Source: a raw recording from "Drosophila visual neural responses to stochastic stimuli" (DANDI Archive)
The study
The authors image neurons of the motion-detection circuit in the optic lobe of living Drosophila during visual stimulation. They alter ion channel expression in single cell types to ask how the timing of excitatory and inhibitory inputs sets the speed tuning of the direction-selective T4 (light-edge) and T5 (dark-edge) cells.

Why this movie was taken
It is one of many recordings, an unselected excerpt that may be uneventful. It shows a female control fly with no manipulation listed (Tm3_ArcLD); other flies carry slowpoke potassium-channel RNAi in Tm3. Tm3 neurons, excitatory medulla inputs to T4, express the voltage indicator ArcLight, which dims slightly on depolarisation. Two-photon imaging, 930 nm excitation; one grey fluorescence panel. The clip runs 0 to 59.69 s, 195 frames about 0.31 s apart, each averaging 4 raw frames (6301-7080 of 10060). Times assume the stated 13 Hz; a series header says 3 Hz, taken to be an error. Frames appear already motion-corrected (black margins or jumps possible), with 1 px smoothing, fixed contrast, gamma 0.8 and 2x enlargement; no bleaching correction was added. Averaging may hide fast or small voltage signals. Horizontal stripes or uniform flicker are probably stray stimulus light. The stimulus during this clip, scale and orientation are not recorded.

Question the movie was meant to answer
How does the Tm3 voltage signal behave over time in an unmanipulated fly in a visual-stimulus session, and is any change visible in this clip?

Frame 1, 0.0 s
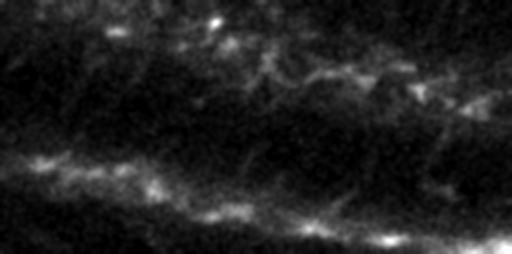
Tm3 neurons are transmedullary cells of the fly's medulla, repeated across the retinotopic map, each gathering L1 signals from several neighbouring columns through collaterals in outer strata such as M1 and M5 [PMC4496578, PMC5435463]. From other work, they depolarise when their patch of visual field brightens. Graded voltage then spreads along each axon to M10, where the cell, probably cholinergic, excites T4 dendrites, and on to endings in the lobula [PMC5435463, PMC4496578]. T4 compares this excitation with differently timed inhibition, so how quickly Tm3 voltage rises and decays should help set T4 speed tuning. Slowpoke potassium channels are manipulated in other flies for that reason, and this control supplies the normal behaviour.

Here the Tm3 arbors form two roughly parallel strata, one dense and nearly continuous, the other patchier with branching processes, separated by a dim zone crossed by a few thin neurites. These are probably the inner output layer and an outer arbor layer of the medulla, but I cannot assign which is which without orientation.

The bright knots are probably varicosities or overlapping branches rich in ArcLight-bearing membrane. Their brightness is not a measure of voltage, because ArcLight reports only change relative to each arbor's own baseline. The arbors look intact and well labelled; whether they are resting or responding cannot be told from one frame.

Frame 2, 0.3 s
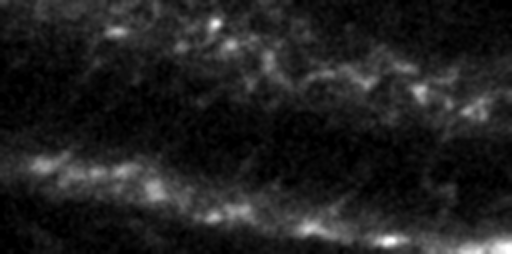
The Tm3 arbors show no convincing voltage response over this third of a second. The same varicosities persist in both strata at nearly the same brightness, and the dense layer does not dim as a whole, as it might if many columns depolarised together.

The patchier stratum changes slightly. Its fine branches look thinner and more broken up, while neighbouring knots keep their positions. Neurites do not remodel this way in 0.3 s, and depolarisation should dim a process without altering its outline, so the likelier causes are photon noise and a small shift of the brain through the focal plane.

This does not show that the cells are silent. In other work, Tm3 responses to brightening are transient and ArcLight changes are typically a few percent, so a brief depolarisation could be diluted within one averaged frame. A real response would have to recur, or persist in the same arbors beyond this frame-to-frame variation.

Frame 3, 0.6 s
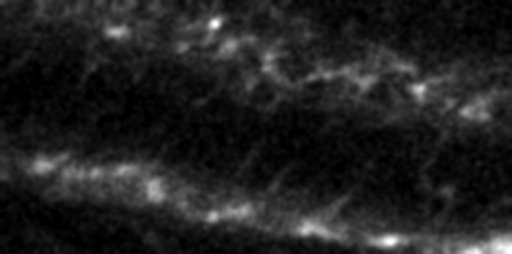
The Tm3 cells again show no coordinated voltage change. In the patchier stratum, one compact varicosity stays bright while a small knot beside it fades and a nearby side branch becomes fainter and more diffuse. Elsewhere in the same layer, fine branches that looked broken at 0.3 s are continuous again. Such mixed, reversing changes between close neighbours fit photon noise better than a shared depolarisation. Neighbouring columns could respond differently to a patterned stimulus, but voltage alone should not redraw a branch's outline.

Several thin, oblique neurites now stand out more clearly where they leave the dense stratum and enter the dim zone. They are probably stretches of Tm3 axon, the route by which graded voltage travels between arbor layers. Their clearer appearance needs neither growth nor a voltage change: so thin a process sends few photons, and its brightness wavers from frame to frame no more than that of equally bright tissue without structure. The dense stratum itself holds its brightness, giving no sign of a layer-wide response.

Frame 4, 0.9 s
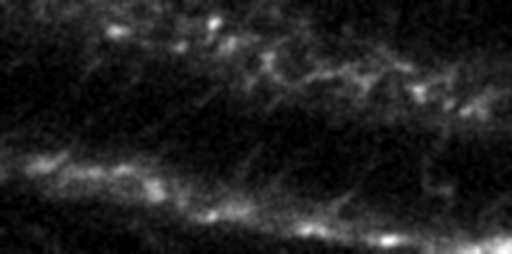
Tm3 voltage shows no coordinated change over this interval either: the dense stratum keeps its brightness, and the varicosities in both layers persist. The small knot beside the compact varicosity in the patchier stratum, which was diffuse at 0.6 s, is now a distinct spot, while the compact varicosity and the larger cluster next to it are slightly dimmer. A shared depolarisation would dim neighbouring branches without sharpening one of them, and the stratum as a whole loses only 2 to 3%, so noise remains the better explanation.

The connecting neurites flicker in the same way. Some stretches near the dense stratum have faded, while parallel, oblique stretches appear closer to the patchier one. Their common slant suggests an array of columnar axons linking the two arbor layers, each so thin that a different part rises above the noise in each frame. In the dim zone, one faint process now looks more continuous and bends toward a small swelling, possibly a side branch or varicosity, though its Tm3 parent cell cannot be traced.

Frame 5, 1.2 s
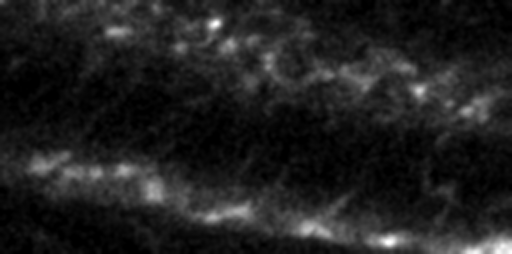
Tm3 arbors in the dense stratum still give no shared voltage signal; what changes is local and mixed in sign. One diffuse stretch sharpens into a continuous process joined to its neighbouring varicosity, while that varicosity loses some of its peak and a small knot nearby blurs into the background. Hyperpolarisation brightens ArcLight and depolarisation dims it, so neighbouring columns could in principle be moving in opposite directions. But the stretch changes in outline as well as brightness, which favours noise.

The oblique axon segments near the patchier stratum have faded again, as expected of thin processes close to the noise floor. By contrast, the faint process crossing the dim zone persists with its small swelling, and a short continuation shows again on the side facing the dense stratum, as it did at 0.3 and 0.6 s. That recurrence makes it more likely to be a real neurite, perhaps an axon with a side branch, than a chance run of noise.

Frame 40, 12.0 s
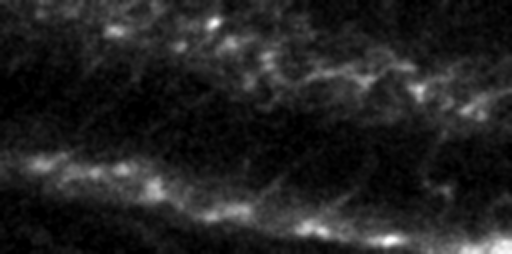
Tm3 brightness does not hold steady over these 11 s, and the strata part company first. At about 1.5 s the dense stratum dims abruptly by about 5% and stays low until about 7 s, while the patchier stratum, averaged over the same period, hardly changes. Depolarisation confined to one layer could do this, since ArcLight dims as cells depolarise. But graded voltage should spread along the axons into both arbor layers, and Tm3 responses are expected to be transient, so a slight tilt of the tissue is at least as likely. Without stimulus times I cannot separate them.

From about 6 s both strata brighten together over several seconds. By 9 to 12 s they stand some 4 to 6% above their opening level, the dense stratum almost 10% above its trough. A shared hyperpolarisation would brighten ArcLight, but the rise is slow and the dim zone gains about 5% too, so slow focal drift or a change in excitation is more likely. It is the opposite of bleaching.

The varicosities keep their places, and in the patchier stratum a short oblique twig shows beneath the paired varicosities. The process crossing the dim zone still carries its swelling, strengthening the case for a real neurite.

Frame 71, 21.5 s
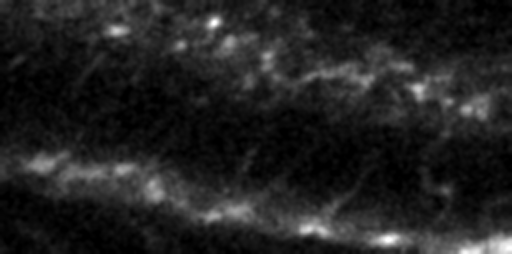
Tm3 voltage shows no new lasting shift by 21.5 s. Both strata brighten a little further until about 15 s, then ease back by 2 to 3% and settle a few percent above their opening level. The dim zone follows the same course, so this looks like the same slow drift in signal rather than voltage. Neither arbor layer has settled into a large, lasting depolarisation, and small transient responses remain possible.

The wiring can be followed in part. The process crossing the dim zone runs, with gaps, from the patchier stratum through its bend and swelling, with a faint continuation toward the dense stratum. This probably marks a neurite linking the two arbor layers, as a Tm3 axon would, though its parent cell remains uncertain. Another axon stretch shows farther from the dense stratum than it did a second before, while its neighbour is faint.

The oblique twig noted at 12.0 s is indistinct in this one frame but was plain within the previous second, and a cluster in the patchier stratum has changed outline. Neither growth nor retraction is that quick; these are faint branches near the noise floor.

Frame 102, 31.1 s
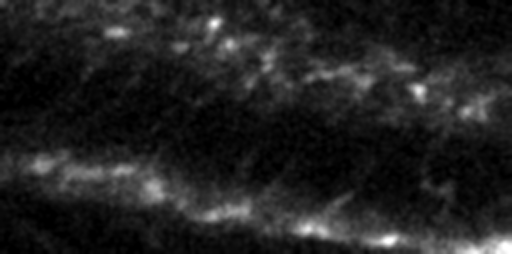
Tm3 cells hold a steady average voltage over this interval, as far as ArcLight can show: both strata end within about half a percent of where they stood at 21.5 s. There is no lasting depolarisation and no net bleaching. Two brief shared changes came and went. Near 23 s both strata brighten for under a second, the dense one by about 3%, during a burst of sideways jerks of the brain. Near 28.5 s both dip by about 2%, together with the dim zone, and recover within about 2 s. Depolarisation would dim both layers, but the first coincides with movement and the second is not confined to the arbors, so I would not assign either to voltage.

The axon stretch rising from the dense stratum looks shorter than at 21.5 s, while its base remains in place. The process crossing the dim zone keeps its bend and swelling, but its link toward the patchier stratum is now faint, having been clearer moments earlier. Retraction would not reverse that fast, and changes of this size are what photon noise gives in so thin a process.

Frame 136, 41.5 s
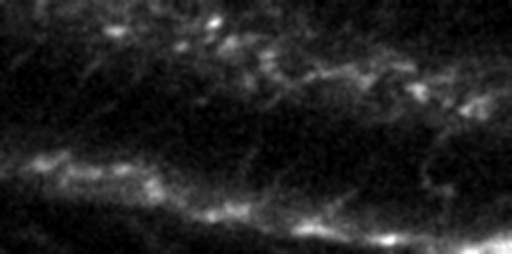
Tm3 arbors show no lasting voltage change after another 10 s. Both strata brighten again by about 2% between 31 and 36 s, with the dim zone, and then ease back to within about 1% of their earlier level. One compact varicosity in the patchier stratum is a little dimmer than at 31.1 s, but it wavers within the last second and its neighbours do not dim with it, so I would not call this depolarisation.

The process crossing the dim zone is clearer, and for about a second rather than in a single frame. It reaches the patchier stratum and runs through its bend to the swelling, with a faint extension toward the dense stratum. This strengthens the case for a link between layers, though it could still belong to more than one cell. In the patchier stratum, a branch joins its neighbouring knots and an oblique twig shows below it again, in the same place as at 12.0 s.

The axon stretch that looked shortened at 31.1 s reaches farther again, though faintly, within the last second. A process that keeps its course while parts of it drop in and out fits photon noise on a fixed axon better than retraction and regrowth.

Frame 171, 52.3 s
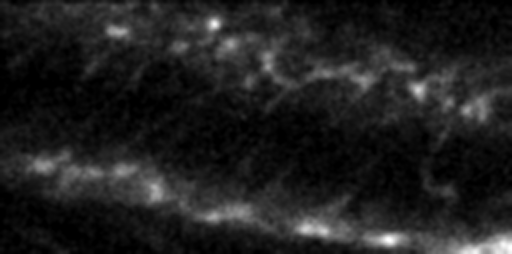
Tm3 arbors dim together over this interval. Between 41.5 and 52.3 s both strata lose about 7%, falling below their brightness at the start of the clip. Sustained depolarisation would dim ArcLight, but the fall is smooth over about 10 s, whereas Tm3 responses are expected to be brief. The dim zone falls by a similar fraction, and the loss is uneven: varicosities near one end of the dense stratum lose almost a tenth and those near the other end hardly anything. Bleaching combined with a slow tilt or focal drift of the tissue explains this better, although a voltage contribution cannot be excluded. The branched cluster nearest the crossing process dims by about as much as its whole stratum, so it is not a local event; its triangular neighbour loses only about 2%.

The oblique twig joins the branch in the patchier stratum at a fork and has recurred over the past second. It slants like the axon segments, and faint pieces toward the dense stratum lie roughly in line with it. It is probably the start of a columnar axon leaving its arbor, the path along which graded voltage would pass between layers.

The crossing process keeps its bend and swelling, but its extension toward the dense stratum is hard to see in these frames.

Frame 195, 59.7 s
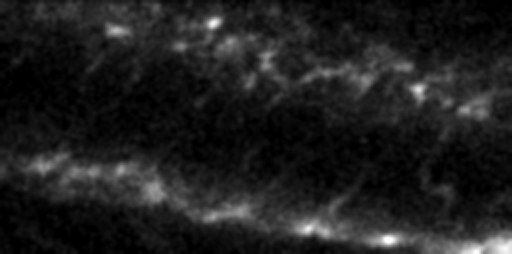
Tm3 arbors end the clip dimmer than they began. Both strata lose roughly another 3% and finish about 5 to 6% below their opening brightness, some 10 to 12% below the level at 31 to 36 s. The loss remains graded, about 14% at one end of the dense stratum and 3% at the other since then, and the dim zone shares it. Gradual bleaching and tissue drift are therefore the likelier causes, though a slow depolarisation cannot be ruled out from brightness alone. The main varicosities keep their places, so the arbors themselves are unchanged.

The axon stretch rising from the dense stratum reaches into the dim zone, having looked fainter and then returned within the past second, too fast for growth. The oblique twig has partly lost its join to the branch, so its identity as an axon remains probable, not proven. The crossing process shows its short extension beyond the swelling again, while its upper link is faint. These neurites flicker no more than equally bright tissue without structure does, so they report photon noise rather than voltage or remodelling.

No brief response common to a whole layer stands out in this last stretch. Tm3's expected transients of a few percent would need arbor-by-arbor traces aligned to the stimulus.

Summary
Tm3 neurons carry brightness-increase signals through the medulla. From other work, each gathers L1 input from several columns, and its axon excites T4 dendrites in M10 before continuing to the lobula [PMC4496578, PMC5435463]. The timing of this graded voltage helps set T4 speed tuning.

Here Tm3 arbors form a dense, nearly continuous stratum and a patchier, branching one, joined by thin oblique neurites. The main varicosities keep their places for the whole minute, but their brightness does not stay constant. At about 1.5 s the dense stratum alone dims by about 5%, until about 7 s. Both strata then brighten together, peak near 15 s at about 6 to 9% above their opening level, stay within a few percent of that until about 36 s, and decline by 10 to 12% to end about 5 to 6% below where they began.

The slow rise and fall are shared by the dim zone, and the fall is graded along the strata, so focal drift or tilt, with bleaching late on, is more likely than voltage. The fine neurites flicker from frame to frame, but no more than equally bright tissue without structure, so their apparent lengthening and shortening is photon noise, not growth.

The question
The movie answers only partly. Change is visible once the arbors are averaged: one step confined to the dense stratum and a slow swing of about 10% in both. The step has the sign of depolarisation and the abruptness of a response, but it lasts over 5 s and does not appear in the patchier stratum, so a small tissue movement is as likely. The slow swing is larger than in three other control flies, whose arbors drift by about 2 to 4% over a minute, and so is not a general feature of unmanipulated Tm3.

No brief, repeated, layer-wide response stands out, and no stimulus rhythm rises above chance. A layer-wide dip of 5% lasting a second would almost always have been noticed, but one of 2% would usually have been missed. Single arbors are noisier still, so Tm3 was not shown to be silent. Without stimulus times, response kinetics cannot be judged; arbor-by-arbor traces aligned to the stimulus are needed.

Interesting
1. The dense stratum dims alone at 1.5 s. I am sure of the dimming and unsure of the cause. If it is voltage, Tm3 would hold different potentials in two arbor layers, perhaps through local synaptic input or channels such as slowpoke. Stimulus times and a voltage-insensitive fluorophore imaged alongside would separate this from movement.

2. One neurite crosses the dim zone with a sharp bend and a swelling, unlike the straighter axon segments. Averaged over each third of the clip, it runs from the patchier stratum through the swelling to the edge of the dense one, so I am fairly sure it is real and links the two. It could be a kinked Tm3 axon with a mid-medulla synaptic site, or another cell that expresses the driver. Sparse labelling and a presynaptic marker would distinguish these.

3. The visible axon segments share a slant relative to the strata. Tm3 axons might shift sideways between layers, offsetting input and output columns, but an oblique imaging plane could produce the same view. My confidence is low; a connectome study could not reproduce an earlier offset between Tm3 and Mi1 inputs, though its Tm3 cells were incomplete [PMC5435463]. Volume imaging with column markers would test it.

4. The dense stratum is nearly continuous, while the other is broken into knots. Tm3 is multicolumnar, so overlap between neighbours may be greater in one layer. I am sure of the difference in this plane but unsure of the cause. Single-cell labelling would test it.

